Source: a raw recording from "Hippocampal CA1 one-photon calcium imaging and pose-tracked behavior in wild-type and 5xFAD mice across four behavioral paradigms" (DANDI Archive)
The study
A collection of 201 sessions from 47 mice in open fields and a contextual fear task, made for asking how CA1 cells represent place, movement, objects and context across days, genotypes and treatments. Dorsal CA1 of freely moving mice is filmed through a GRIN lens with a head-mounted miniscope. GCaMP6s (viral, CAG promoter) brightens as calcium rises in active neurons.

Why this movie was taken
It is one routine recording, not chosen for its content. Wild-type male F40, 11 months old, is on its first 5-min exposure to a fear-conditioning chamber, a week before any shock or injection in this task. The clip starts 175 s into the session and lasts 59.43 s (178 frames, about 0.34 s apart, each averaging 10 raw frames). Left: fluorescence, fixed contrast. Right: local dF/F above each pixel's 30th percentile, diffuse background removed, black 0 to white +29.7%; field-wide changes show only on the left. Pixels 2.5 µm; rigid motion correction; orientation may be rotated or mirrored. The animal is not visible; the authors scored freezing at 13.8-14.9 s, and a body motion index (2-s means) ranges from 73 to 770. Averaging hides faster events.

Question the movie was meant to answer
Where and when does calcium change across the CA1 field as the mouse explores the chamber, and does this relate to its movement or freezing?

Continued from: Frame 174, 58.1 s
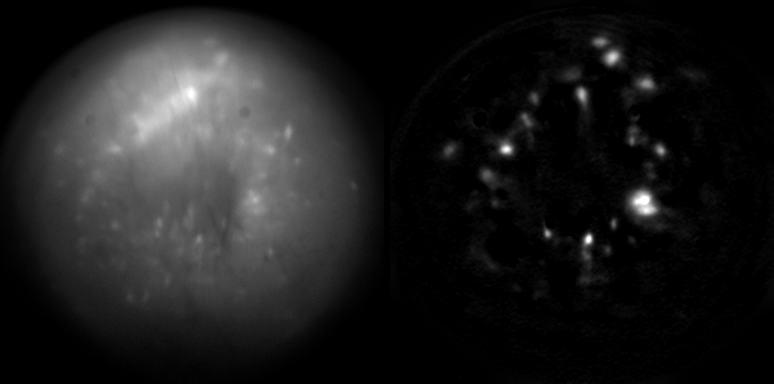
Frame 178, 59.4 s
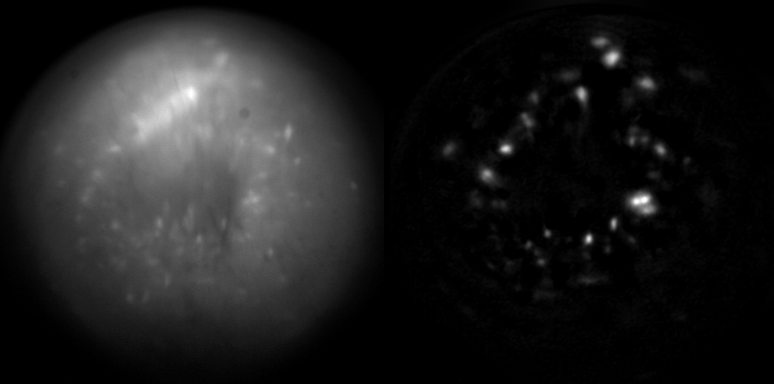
CA1 ends the clip by letting much of its last group run down while a few cells join. The merged group beyond the streak loses its halo and resolves into at least three somata. Its lower member weakens while two neighbours stay bright, so the earlier blur was partly scattered light or a deeper cell. Two lower-field somata fade, one losing the signal trailing below it, as calcium is cleared.

Meanwhile a soft-edged soma along the row beside the raw-bright tissue sharpens and brightens by 58.8 s, and a slender cell in the dark streak, active earlier near 52 s, brightens again by 59.1 s. Both hold, and the streak cell emerges in raw fluorescence, so new calcium entry is likely, although changing dark specks show that motion contributes to the sharpening.

Across the minute, CA1 cells turned over sparsely, some firing repeatedly. Recruitment came before, during and after the single freezing bout, so these frames support no freezing link. Nor did the number of onsets follow the coarse body-motion index: cells joined both in the most vigorous window, 8-10 s, and in the stillest, 50-52 s. Faster movement effects or place coding would need each cell's trace aligned with tracked behaviour.

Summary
In CA1, spikes admit calcium and GCaMP6s brightens, then fades over seconds as calcium is extruded, so each bright soma marks recent firing. Over the minute, a small, changing minority of cells was active. At 0 s two elongated cells beside the raw-bright tissue dominated while the whole field was dimming, perhaps the tail of a broader event. Scattered groups joined near 5, 9.7, 11 and 12.8 s. After the freezing bout (13.8–14.9 s), activity moved to a quieter area by 16–18 s. Broader recruitment came near 24.5–26, 30–31 and 36 s, separated by partial lulls. A few strong cells dominated at 39–41 s, and another broad group built from 49 s to the end. Most onsets took a frame or two, whereas declines lasted seconds. Several cells fired repeatedly. Diffuse raw fluorescence rose by about 4–7% with the groups near 5, 9.7, 31 and 36 s, with little displacement at 5 and 36 s. That supports shared input reaching neuropil and out-of-focus cells too, though inputs were not measured. In voltage imaging of mice exploring a new maze, CA1 ensembles fired together during both running and immobility (PMC12517686). Brain motion contributed to some changes, especially at 9.4 s and from 49 to 56 s.

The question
Partly. The movie clearly shows where and when calcium changes: mainly in scattered somata, sometimes with processes, plus small field-wide rises and falls. The frames at 11.1, 24.5, 48.0 and 59.4 s show different active sets. It gives no support for a freezing link: signals were already sagging before freezing, and cells joined during the bout at about the usual rate. One bout of about a second, seen with a slow indicator, cannot exclude an effect. Nor does recruitment follow the 2-s body-motion index. Onsets per window were uncorrelated with it (rank correlation about −0.1, p about 0.6), and cells joined in both the most vigorous window (8–10 s) and the stillest (50–52 s). Faster or cell-specific movement effects remain open, and place is untested because position is not shown. The brain was most displaced in that still window, and the field about 12% dimmer than at 47 s, so focus is a caveat there.

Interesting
1. The upper flank cell bright at 11.1 s probably fired again from 49.7 s, since it occupies nearly the same site after local displacement is allowed for. The left-hand member of the late group lies about 12–15 µm from its early counterpart, so it is probably another cell. Co-activation could mean shared input or overlapping place fields, although a two-photon study found that neighbouring CA1 place cells are no more alike than distant ones (PMC12933062). Confidence is moderate for identity and low for cause. Extract separated traces and compare them with position across the session.

2. Some neurons fired repeatedly. The elongated lower-cluster cell brightened near 9.7, 12.8 and 24.5 s, and a small soma in the same cluster near 9.4, 16, 40.6 and 57 s. Two neighbours beside the raw-bright tissue lit up together near 16.8, 26 and 30 s, but only one did at 51 s. The elongated signal at 41–50 s is centred about 20 µm away, so it is probably an overlapping neighbour. These may be place cells on repeated visits, excitable neurons or interneurons. Confidence is high for repetition, low for the cause. Map each event onto position and test identity with cell-type-specific labelling.

3. Two processes lost raw fluorescence faster than their somata (20.8–22.8 and 56.7–58.1 s), although the first declined in parallel with its soma until 20.8 s. Dendrites may clear calcium faster because of their high membrane-to-volume ratio. Confidence is moderate, because focus shifts and overlap could mimic this. Fast two-photon imaging of sparsely labelled cells would test it.

